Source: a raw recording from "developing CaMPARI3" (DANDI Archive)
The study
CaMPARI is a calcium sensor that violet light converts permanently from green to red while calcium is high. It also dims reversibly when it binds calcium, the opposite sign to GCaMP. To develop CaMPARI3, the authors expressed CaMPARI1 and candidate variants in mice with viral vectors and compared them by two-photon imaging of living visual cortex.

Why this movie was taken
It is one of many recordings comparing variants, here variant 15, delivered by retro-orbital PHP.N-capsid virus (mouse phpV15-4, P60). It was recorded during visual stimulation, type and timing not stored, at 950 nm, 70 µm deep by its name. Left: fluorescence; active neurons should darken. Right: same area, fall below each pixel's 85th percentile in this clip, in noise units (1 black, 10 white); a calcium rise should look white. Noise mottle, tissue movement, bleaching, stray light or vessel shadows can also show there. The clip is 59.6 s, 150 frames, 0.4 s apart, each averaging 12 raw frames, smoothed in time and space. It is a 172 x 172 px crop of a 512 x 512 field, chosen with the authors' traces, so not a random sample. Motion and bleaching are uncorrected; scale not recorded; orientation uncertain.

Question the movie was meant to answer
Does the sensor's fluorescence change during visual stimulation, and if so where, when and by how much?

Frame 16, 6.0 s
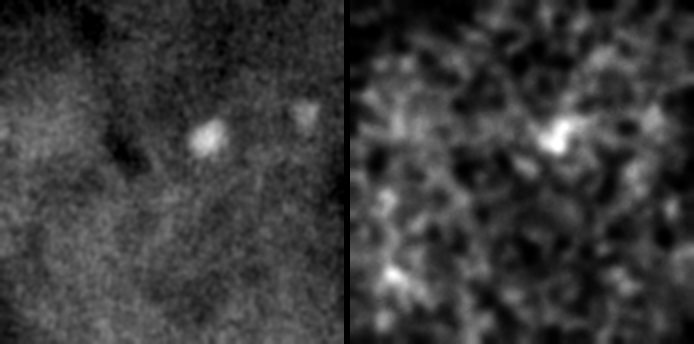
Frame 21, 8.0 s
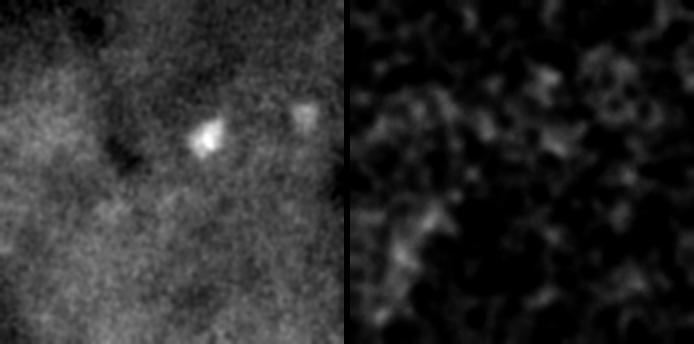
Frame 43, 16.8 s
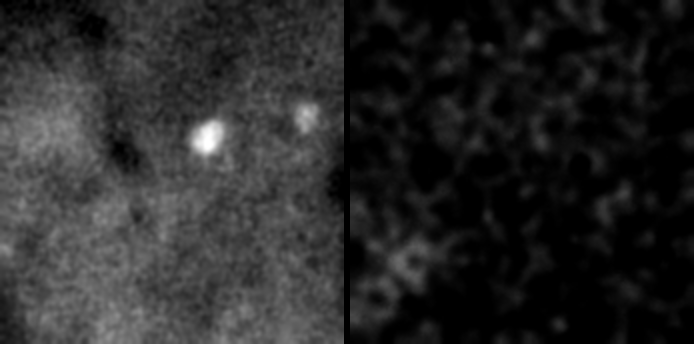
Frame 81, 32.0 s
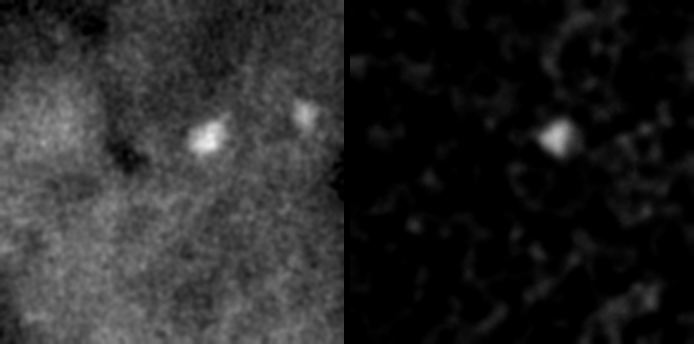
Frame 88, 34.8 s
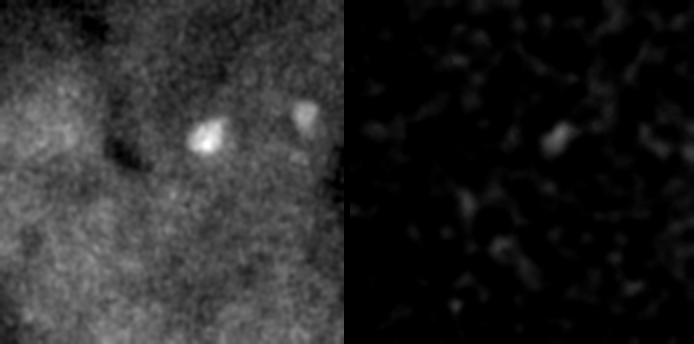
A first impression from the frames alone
Shared, reversible dimming every 8.0 s throughout the clip. Seen: the process-rich tissue dims by about 3-5% with minima at 5.6, 13.6, 21.6, 29.6, 37.6, 45.6 and 53.6 s and recovers each time, with no net loss. Known: 4 s grating plus 4 s grey has been used with CaMPARI1 (PMC9871923), and calcium-insensitive GFP also dims during gratings in this area (PMC12119086). Inference: so strict a clock suits a stimulus better than free vasomotion. Calcium in many fine processes and stimulus-driven dilation of overlying vessels both predict dimming, because this sensor has a negative sign, so the field signal of such a sensor can carry a large blood component.

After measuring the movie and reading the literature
Brain tissue dims every eight seconds with stimulus
In one mouse's visual cortex, at two depths, the whole field of a calcium sensor dims by a few percent every 8 seconds on what looks like the clock of a repeating visual stimulus; its fast start fits calcium in the tangle of nerve fibres better than blood, but no control recording exists to prove it.

The tissue dims on a strict clock. In 7 of 7 cycles the field reaches its minimum 8.0 s after the last; that period explains 67% of the variance, p=0.002 against surrogates. The mean dip is 2.8% of raw counts, from 1.0 to 4.1%, and brightness is not lost over the minute. Loss scales with brightness, so it is not stray light or offset. Image shift accounts for part of the variance, but most of the rhythm remains when it is removed. Averaging and excerpting may inflate the dip and blur its onset, not create the clock.

The stimulus reading is likely but has no log behind it. The rhythm is significant in 3 of 6 movies from 2 of 5 mice; timed from the start of recording, these three agree within 0.7 s. In three movies it is not significant, and V12-2 is nearly flat. The frame count and the same group's published protocol both fit 4 s grey plus 4 s grating. V9-3 is confounded by movement: shift explains 57% of its brightness variance. The clean repeat is thus the same mouse at another depth.

The first reader proposed that such a field signal can carry a large blood component. That is neither shown nor excluded; for the fast start the evidence leans to calcium. In 3 of 3 rhythmic movies the field falls before the brightest object, by 0.2-0.7 s; in single cycles it led in 10 of 14, short of significance, and never lagged by more than 0.35 s. It turns round within 1-2 s, and the one vessel-like gap measured did not widen, where a simulated 10% dilation would have shown. Other measurements go the other way. Fine structure loses contrast about as much as the field in the main movie and V9-3, as under a shadow. Two deep somata keep contrast early but lose it 1.4-2.2 s later, which could be slow calcium or late blood. Recovery is incomplete after 4 s in two movies. Different sensor kinetics in fibres and somata could explain the lead. A calcium-insensitive fluorophore or vessel dye is needed to decide.

Reliable, coherent neuropil responses to gratings are known with positive-going indicators (PMC5519560), GFP dimming during gratings is known (PMC12119086), and somatic CaMPARI1 dimming under this protocol is reported (PMC9871923). What is left is a new case of a known kind: the field response of this negative sensor, measured. Its practical use is to recover likely stimulus timing in the recordings where the rhythm is clear, and to warn that soma traces there include a shared field signal.

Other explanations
1. Vessel dilation shadowing the field. For: GFP dims during gratings in mouse V1 L2/3; dimming roughly proportional to brightness; structure contrast falls with the field in main and V9-3. Against: field leads the brightest object in 3 of 3 movies, quick turn-round, one vessel-like gap not widening; surface vessels were not imaged. As main cause of the fast dip about 20%; as a slower added part (incomplete recovery after 4 s in two movies, late contrast loss in deep somata) about 55%, untested. If the grating came first, the field would dip 4 s after onset, which suits blood better; the lead over somata does not depend on the order.
2. Free vasomotion or breathing: phase agrees with recording start across movies; about 3%.
3. Stray light or detector offset: loss scales with brightness; under 2%.
4. Laser-power modulation: V12-2 nearly flat, and brightness-normalised loss differs between movies; about 2%.
5. Tissue motion or focus: shift explains 23% of variance in main, 12% at 130 um, 57% in V9-3; 8 s share left 54, 84 and 39%. About 7% as main cause in the main movie; V9-3 open.
6. Excerpting, averaging, smoothing: clips were placed on the clearest local dip, which can inflate amplitude; 0.4 s averaging and smoothing blur onset and make lags under about 0.4 s uncertain. None can make an 8 s clock.

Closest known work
Nearest: PMC9871923 (opened): CaMPARI1, same group, 950 nm, 30 Hz, 4 s gratings with 4 or 8 s grey, light anaesthesia; somata dim. Left as new: a measured whole-field dip, its clock and its timing against somata.
PMC5519560 (opened): V1 neuropil answers gratings more reliably than neighbouring somata and is coherent over 200 um; same biology, positive-going indicators.
PMC12119086 (opened): GFP dims during gratings in V1 by haemodynamic occlusion; same sign, calcium-insensitive protein, behaving mice.
PMC6202339 (opened): CaMPARI2, 950 nm, 4 s gratings, 8 s blank; neuropil correction r=0.6 applied.
PMC10570384 (opened): same group, 4 s grating plus 4 s grey with jGCaMP7s.
PMC5285378 (opened): arteriole-dilation database; no usable latency in passages read.

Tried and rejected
The claim that somata at 130 um are silent was dropped: their contrast follows the field 1.4-2.2 s later. V9-3 as a clean replicate was dropped: image shift explains 57% of its brightness variance. Automatic soma segmentation found no usable objects, so discs were hand-placed. Noise-derived detector offset ranged 53-165 counts between movies, so absolute percentages are uncertain. Dip size by supposed direction did not visibly agree between the two recordings of mouse V15-4. Clustering of steepest-fall times was significant in main and 130 um (p=0.005, 0.001) but not in V9-3, V15-3 or V15-1 (p=0.11-0.15). No published arteriole latency was obtained.

